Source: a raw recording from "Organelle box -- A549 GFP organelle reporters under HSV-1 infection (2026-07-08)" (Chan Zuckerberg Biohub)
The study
Live A549 human lung adenocarcinoma cells, each well carrying one GFP-tagged organelle marker, are left uninfected or infected with mCherry-tagged herpes simplex virus 1 (HSV-1) at MOI 3 and imaged on a spinning-disk confocal every 3 h.

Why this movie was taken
It is one of 18 uninfected control fields (wells A2, D2) for this marker, for comparison with 32 infected fields (wells B2, C2). It was not chosen for what it shows. Top left: GFP-TOMM20, mitochondrial outer membrane, a maximum projection that may not span the cells' whole depth. Top right: label-free phase, one plane, reconstructed from brightfield. Bottom left: the viral mCherry channel, one plane; no virus was added here. Bottom right: Hoechst (DNA), one plane. There are 7 frames, at 0, 3, 6, 9, 12, 15 and 18 h after virus was added to the infected wells; 0.351 µm per pixel. Cells can move, divide or detach unseen between frames. Contrast is fixed, fluorescence is shown with gamma 0.7 and the brightest parts can saturate; bleaching, drift and focus are not corrected. Fields of one well may overlap and are not independent replicates.

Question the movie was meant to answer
Without virus, how do the mitochondria, nuclei and cell layer look over 18 h, and what, if anything, changes?

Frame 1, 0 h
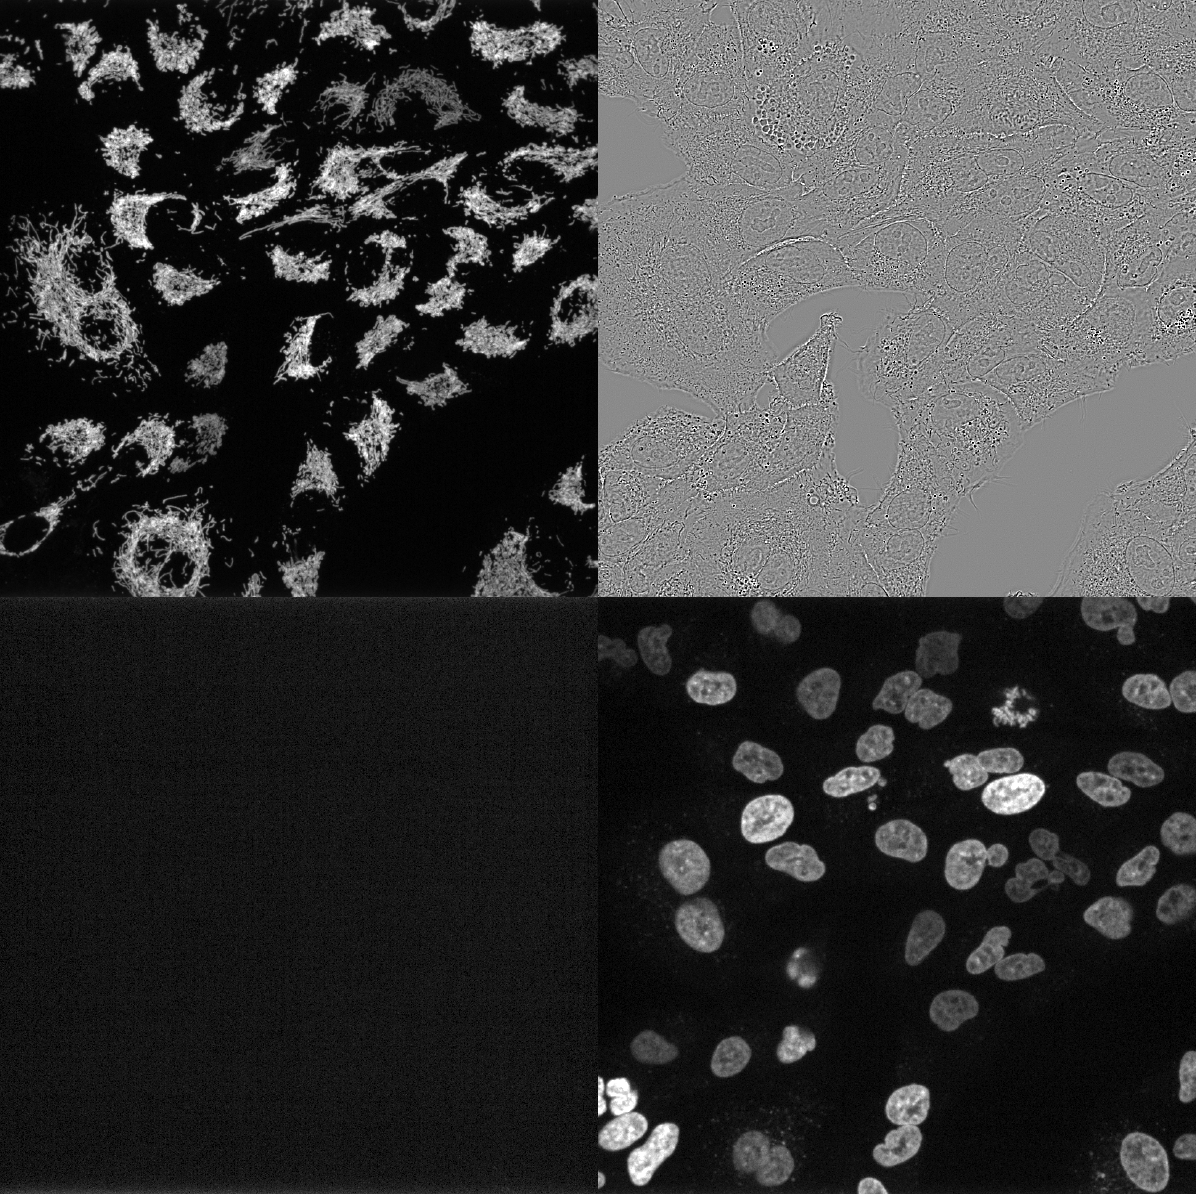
These are A549 cells, a lung adenocarcinoma line that grows as a spreading epithelial sheet. GFP-TOMM20 marks the mitochondrial outer membrane. Mitochondria supply ATP and take part in apoptosis, and fusion, fission and transport along microtubules set their shape and place. In other work, HSV-1 elongates mitochondria and moves them towards the nucleus (PMC11045090). This well shows what the cells do without virus, so changes from growth, crowding or repeated imaging can be recognised.

At 0 h the sheet is mostly joined but incomplete, with roughly an eighth of the field still open substrate that flat border cells could spread into. Most cells gather their mitochondria into a dense cap or crescent beside the nucleus, probably around the microtubule-organising centre, while the largest cells extend separate filaments outward. Differing GFP levels probably reflect uneven expression more than mitochondrial activity.

The population is cycling and uneven: one cell holds condensed chromosomes in a prometaphase-like ring, with a dimmer mitochondrial arc spread around them. Large, paired and lobed nuclei, some with micronuclei, suggest the unstable ploidy common in this line. Near a gap, two small neighbouring cells share bright, clumped, partly out-of-focus chromatin and similarly dim, compact mitochondria. They are probably sisters leaving mitosis, although one frame cannot exclude early death. One cell is ringed by vesicles, perhaps lipid droplets or vacuoles. The viral channel shows only background, as expected.

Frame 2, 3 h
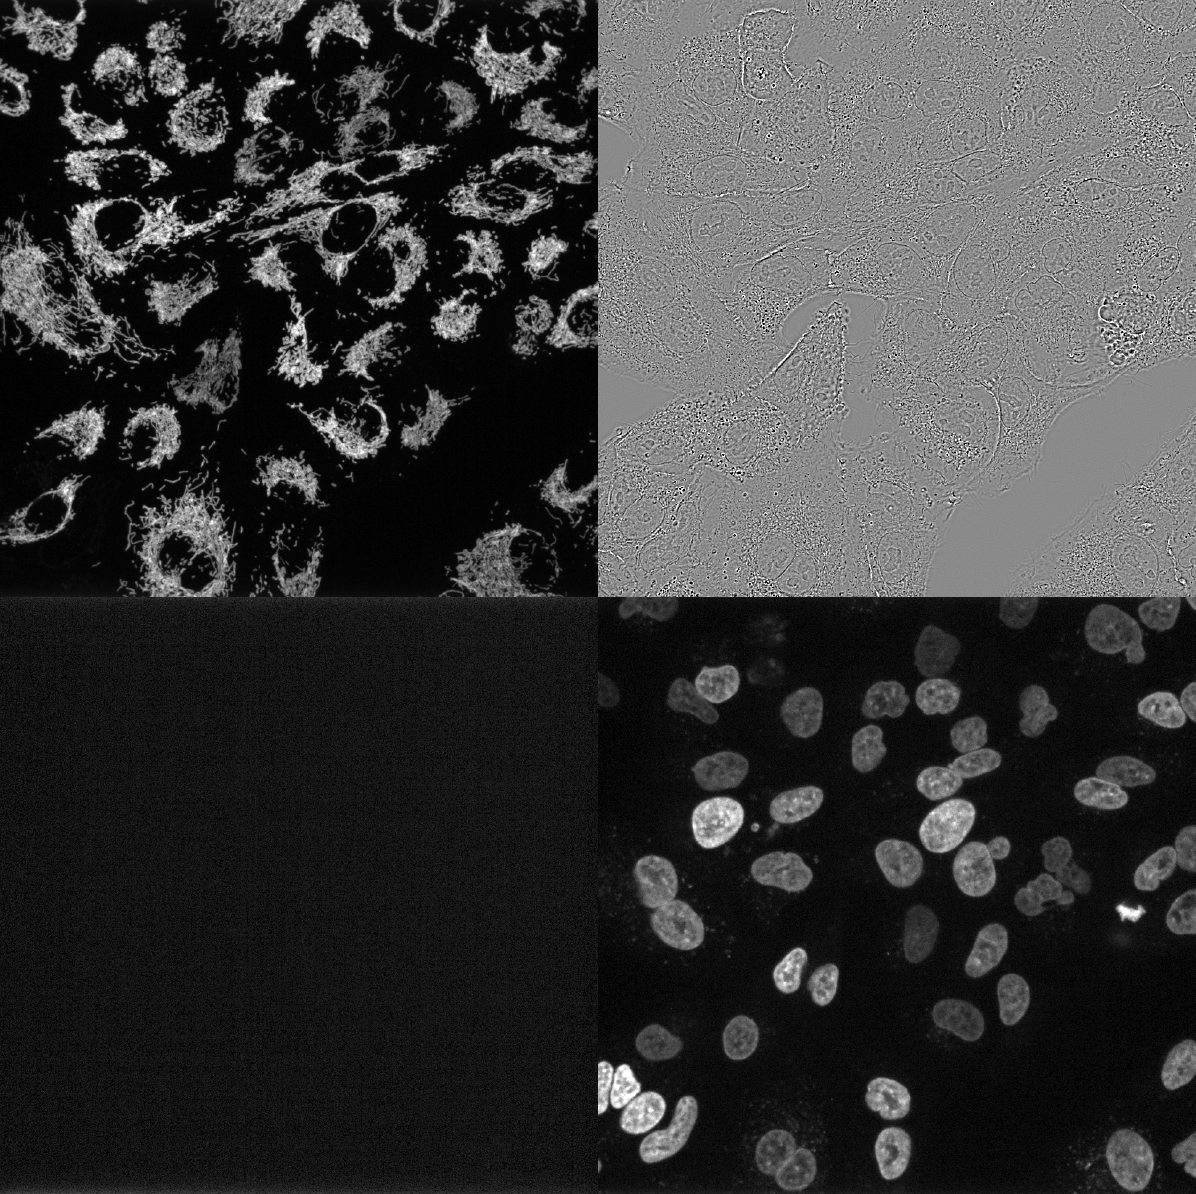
The sheet is spreading and proliferating. Cells have advanced over much of the open substrate, which falls from roughly 12% to 8% of the field, nearly closing the gap beside the largest cell and narrowing the others, probably by lamellipodial crawling.

The prometaphase-like cell has probably divided: its condensed chromosomes are gone, and two new interphase nuclei lie nearby, each with the mother's dim GFP-TOMM20, as expected if mitochondria are shared between daughters. The two small cells with clumped chromatin beside the central gap have become two intact interphase nuclei lying together under a well-spread, dim mitochondrial network, which fits sisters respreading after mitosis. Another cell has rounded up with compact, bright chromatin and clustered mitochondria. This is probably metaphase, although its blebbed surface leaves early death possible. A raised pair with out-of-focus nuclei may also be finishing division.

The vesicles that ringed one cell are no longer visible in the phase plane, so the cell has probably lost or moved them. Its mitochondria now surround its nucleus.

Mitochondria remain filamentous, but several other crescents now encircle their nuclei, including those of two bright-nucleus cells, probably as organelles are repositioned while cells move and change shape.

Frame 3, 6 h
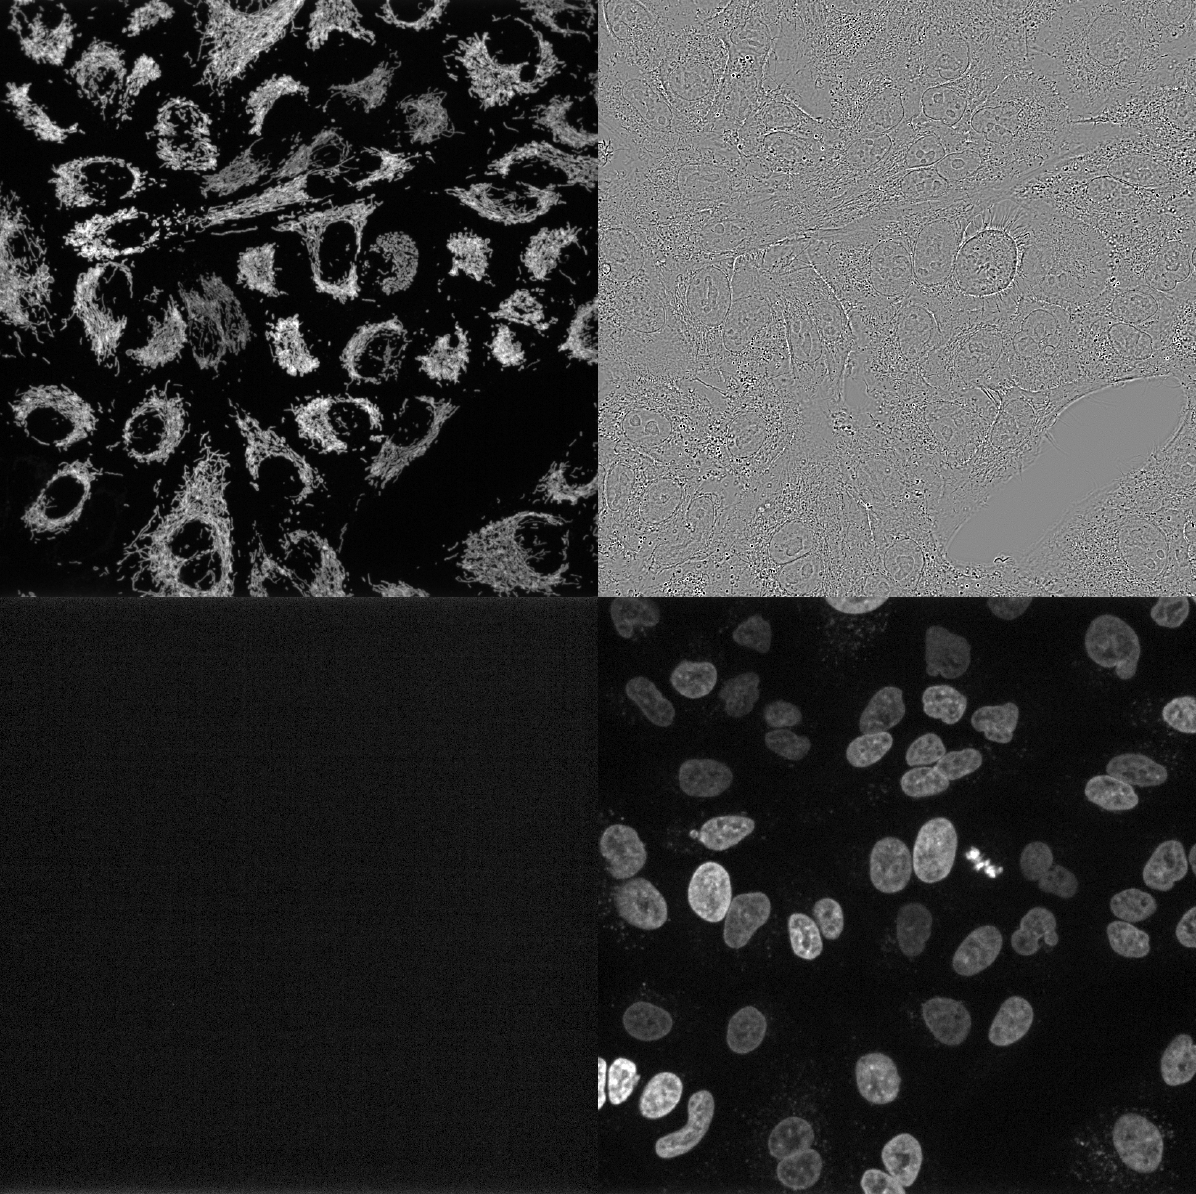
The sheet keeps dividing and closing up. The rounded cell with compact chromatin has probably completed mitosis: two small interphase nuclei now occupy its place, each with its own mitochondrial cluster. This makes early death unlikely. The raised pair has flattened away too, consistent with daughters respreading. The cell that carried the vesicles at 0 h has probably divided as well. In place of its single ringed nucleus lie two small nuclei side by side, with mitochondria as short pieces densest at the two far ends.

A central cell, probably the one that had a small satellite nucleus at 3 h, has entered mitosis. Its chromosomes form a ragged, plate-like group, and it has rounded up on retraction fibres that keep it tethered to the substrate. Its mitochondria have changed from a filamentous arc to a crescent of short fragments outside the chromosome region. In other work, mitotic CDK1-cyclin B phosphorylates Drp1 and promotes fission, which helps share mitochondria between daughters (PMC7998912); that probably applies here.

Interphase neighbours mostly retain filaments, so the fragmentation is not sheet-wide. Cells have almost sealed the central gap and shrunk the largest opening to an enclosed oval, leaving under 5% of the field open, probably by continued crawling, with growth adding cells.

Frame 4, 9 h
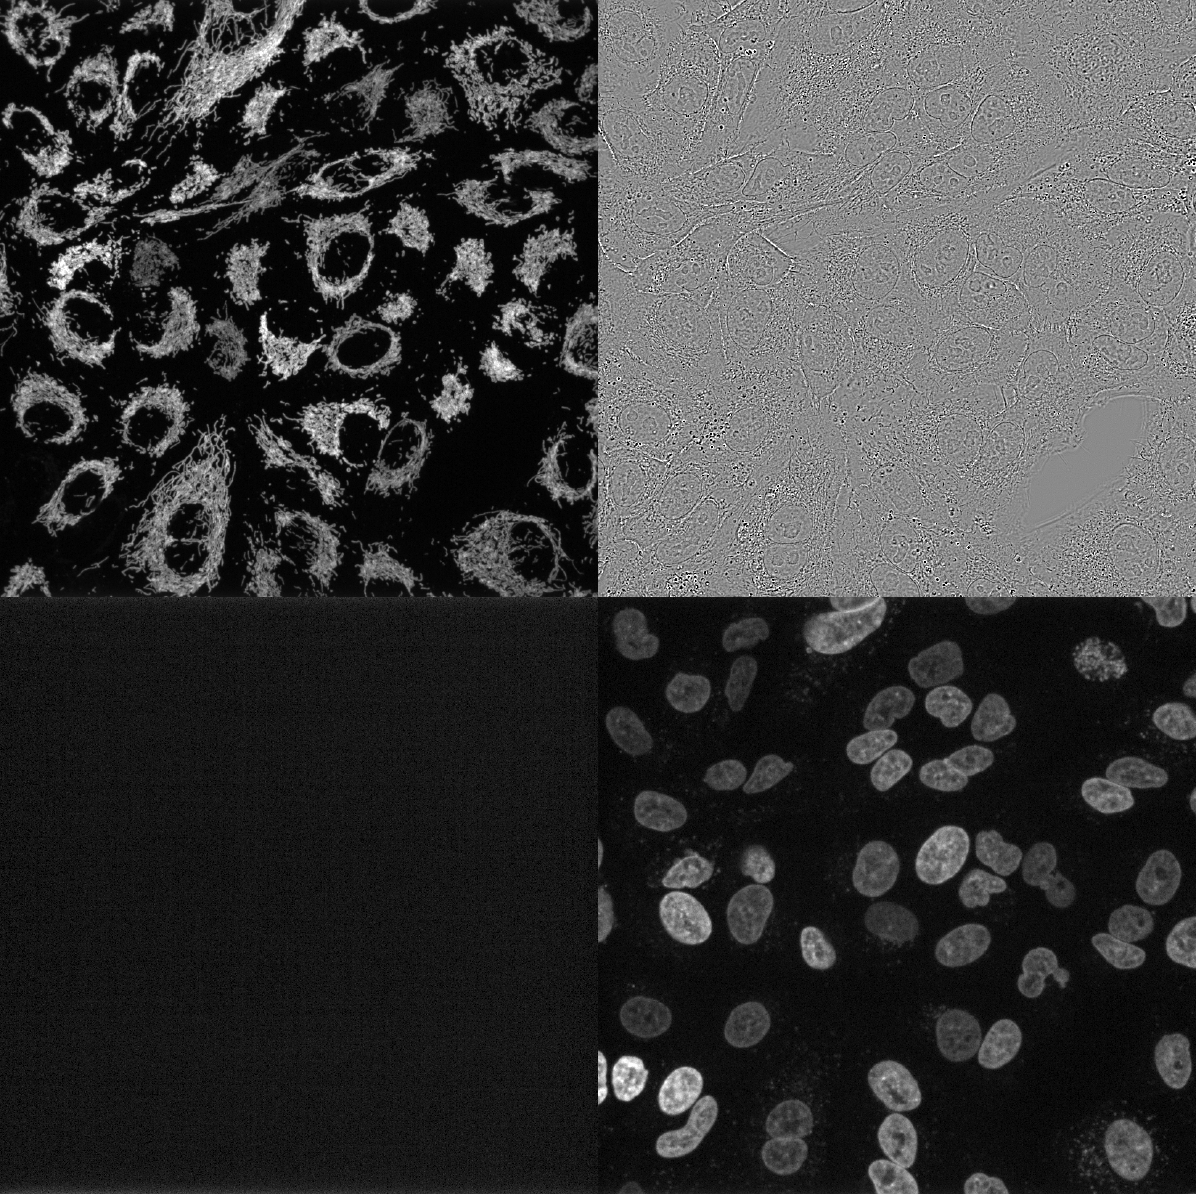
The central cell has probably finished mitosis, and another is beginning it. In place of the ragged plate lie two small, lobed interphase nuclei, each with a compact mitochondrial cluster on the side away from its sister. This fits inheritance of the mother's fragmented mitochondria by both daughters; the lobing might reflect imperfect chromosome alignment, though young nuclei can also be irregular.

A large cell that had a blebbed nucleus now has granular, condensing chromatin, probably prophase. It remains flat, with mitochondria still a broad network around the nucleus, so the fragmentation seen in the rounded mitotic cell probably comes later.

Two adjacent nuclei under one dim, parallel mitochondrial network have probably separated as sister cells with similarly dim GFP-TOMM20. One now looks rounded and raised, with tightly packed mitochondria.

Cells on the sheet side have advanced into the last large opening, cutting it to a smaller pocket. Most interphase mitochondria stay filamentous, showing no sheet-wide stress.

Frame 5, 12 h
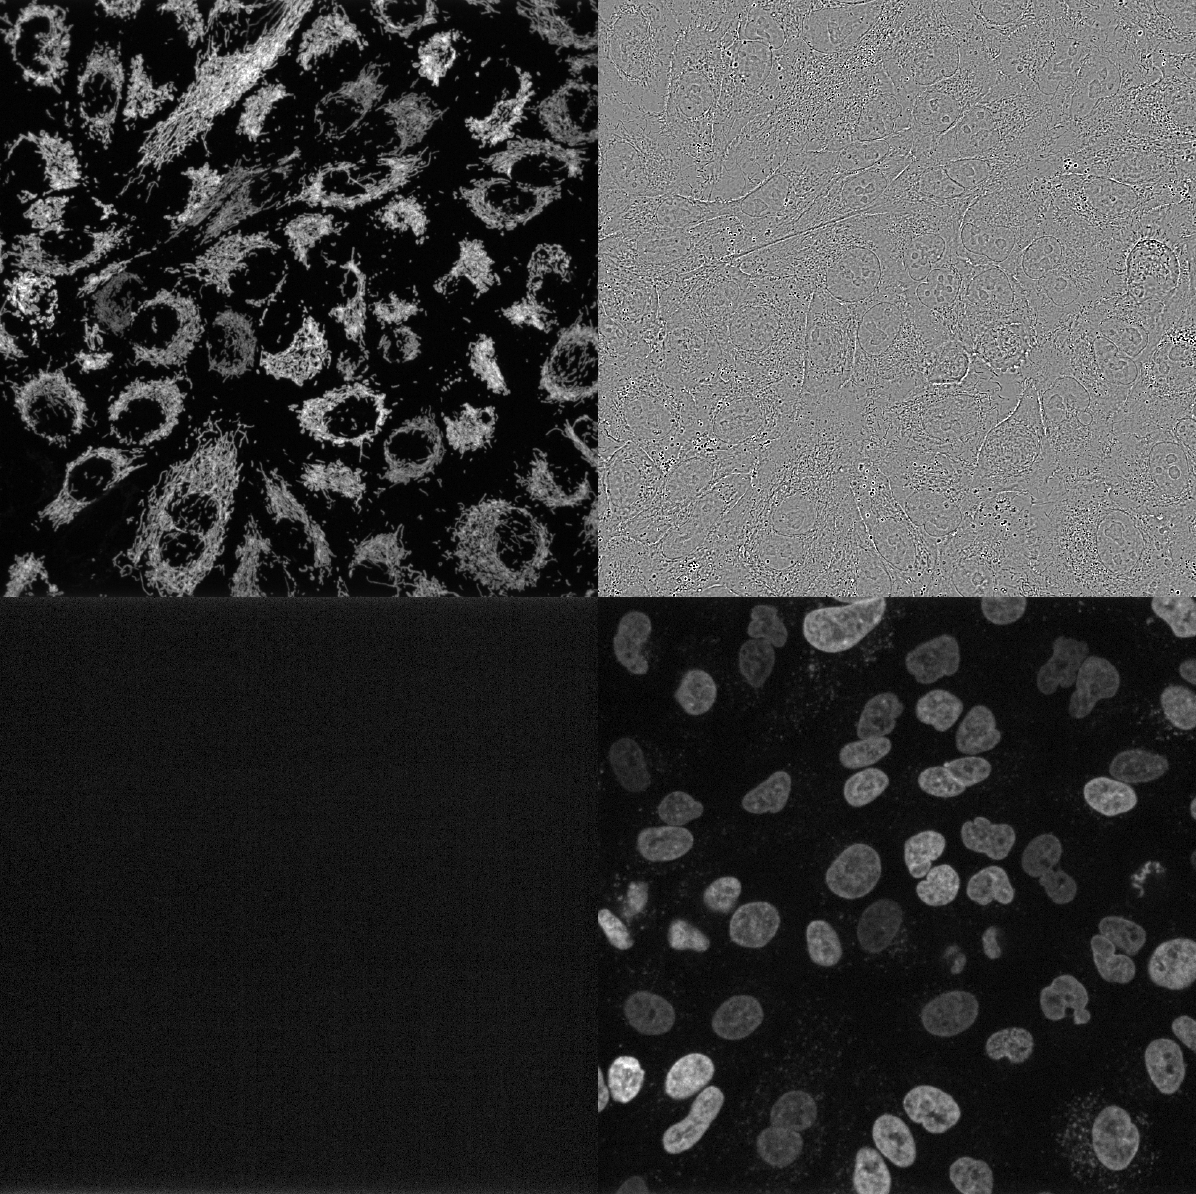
The sheet has closed its last opening and is still dividing. Cells now cover the remaining pocket, probably through crawling plus added daughters.

The large prophase cell has probably completed mitosis: two lobed nuclei lie in its place, with mitochondrial clusters on their outer sides, as in the earlier sister pair. This supports the prophase reading and suggests that mitochondria are commonly inherited from opposite ends of the dividing cell. A large central cell has probably done the same, its single nucleus and mitochondrial ring replaced by two nuclei with separate clusters. A bright-nucleus cell toward the opposite side has probably divided too, leaving two compact nuclei with separate clusters. In both these pairs each nucleus carries roughly a third to a half of the Hoechst signal of the presumed mother, as expected after chromosomes are shared. Just below the central pair, two very small, compact nuclei in rounded cells replace another ringed nucleus, probably daughters fresh from telophase.

Near the sheet's side, another cell has rounded up with ragged, condensed chromatin, probably prometaphase or metaphase, and its mitochondria are pushed outside the chromosomes.

The dim, rounded sister cell now shows a spread mitochondrial crescent, so it has probably flattened again. Most interphase networks persist despite crowding, and the viral channel stays at background.

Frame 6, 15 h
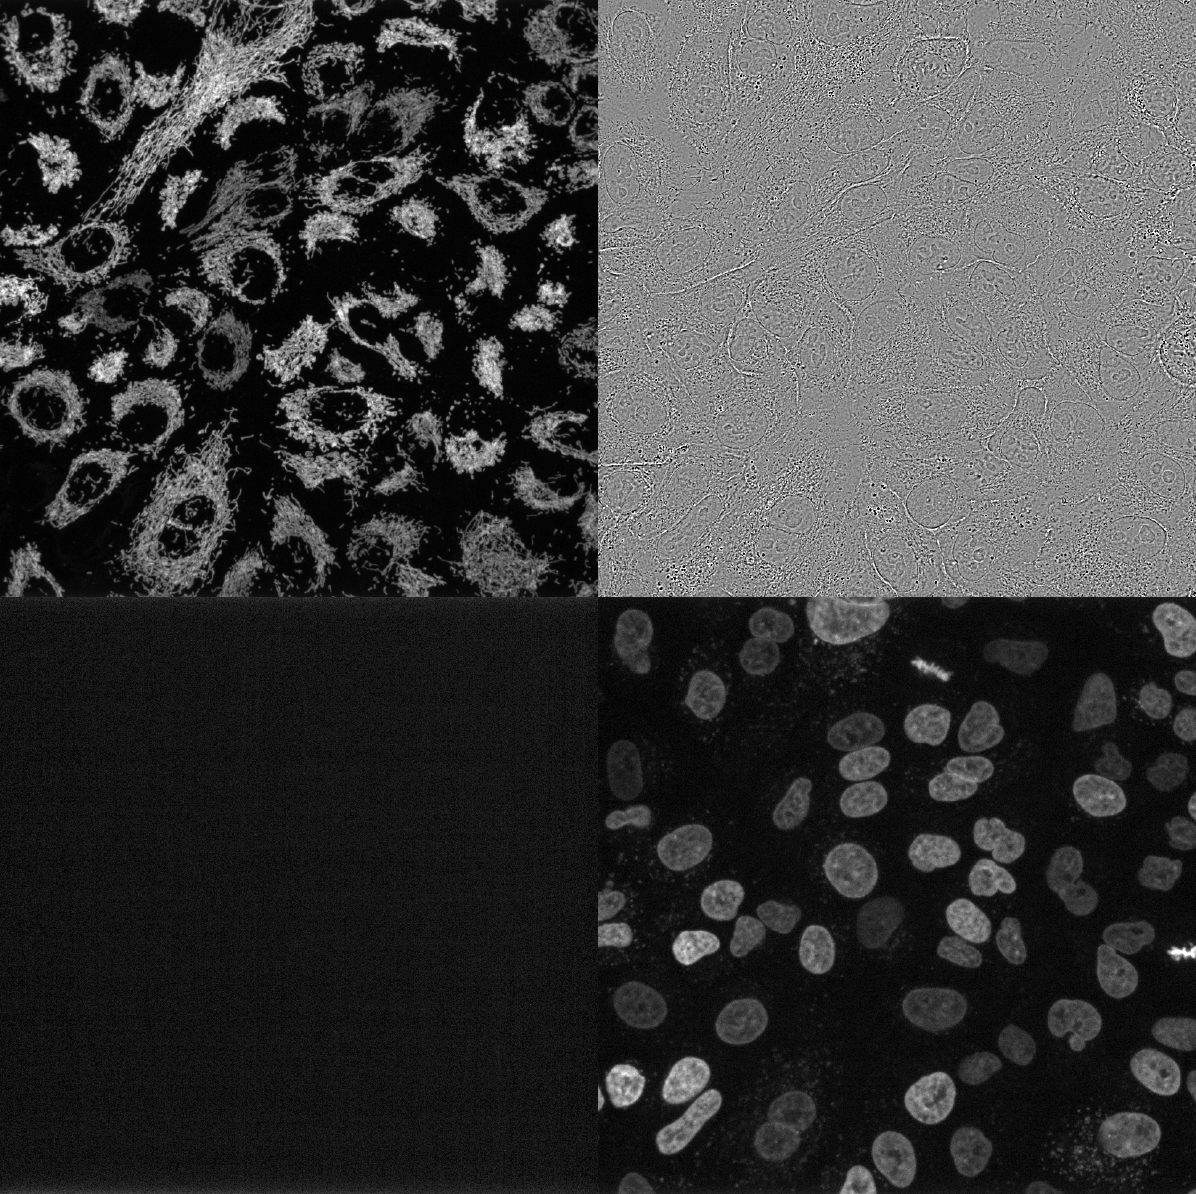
The closed sheet keeps proliferating, so covering the substrate has not stopped the cell cycle. The cell with ragged chromatin near the sheet's side has probably divided: two interphase nuclei lie there with separate mitochondrial clusters. The two tiny nuclei I read as telophase daughters have enlarged, fitting decondensation and mitotic exit. At least three further cells have probably divided too: two had one nucleus ringed by mitochondria at 12 h, and a third, near the sheet's side, had a mitochondrial arc over one large, dim nucleus where two smaller dim nuclei now lie. In several of these pairs the mitochondria again sit on the sides facing away from the sister, strengthening the pattern of inheritance from opposite poles.

Two other cells have rounded up with sharp, edge-on metaphase plates. The upper one's dense mitochondrial cap has become a ring of short pieces around a cleared centre, probably where spindle and chromosomes exclude them.

The large lower cell still keeps two overlapping nuclei within one mitochondrial network, so it is probably binucleate. Interphase cells otherwise remain filamentous, with no sheet-wide fragmentation or death, and the viral channel stays at background.

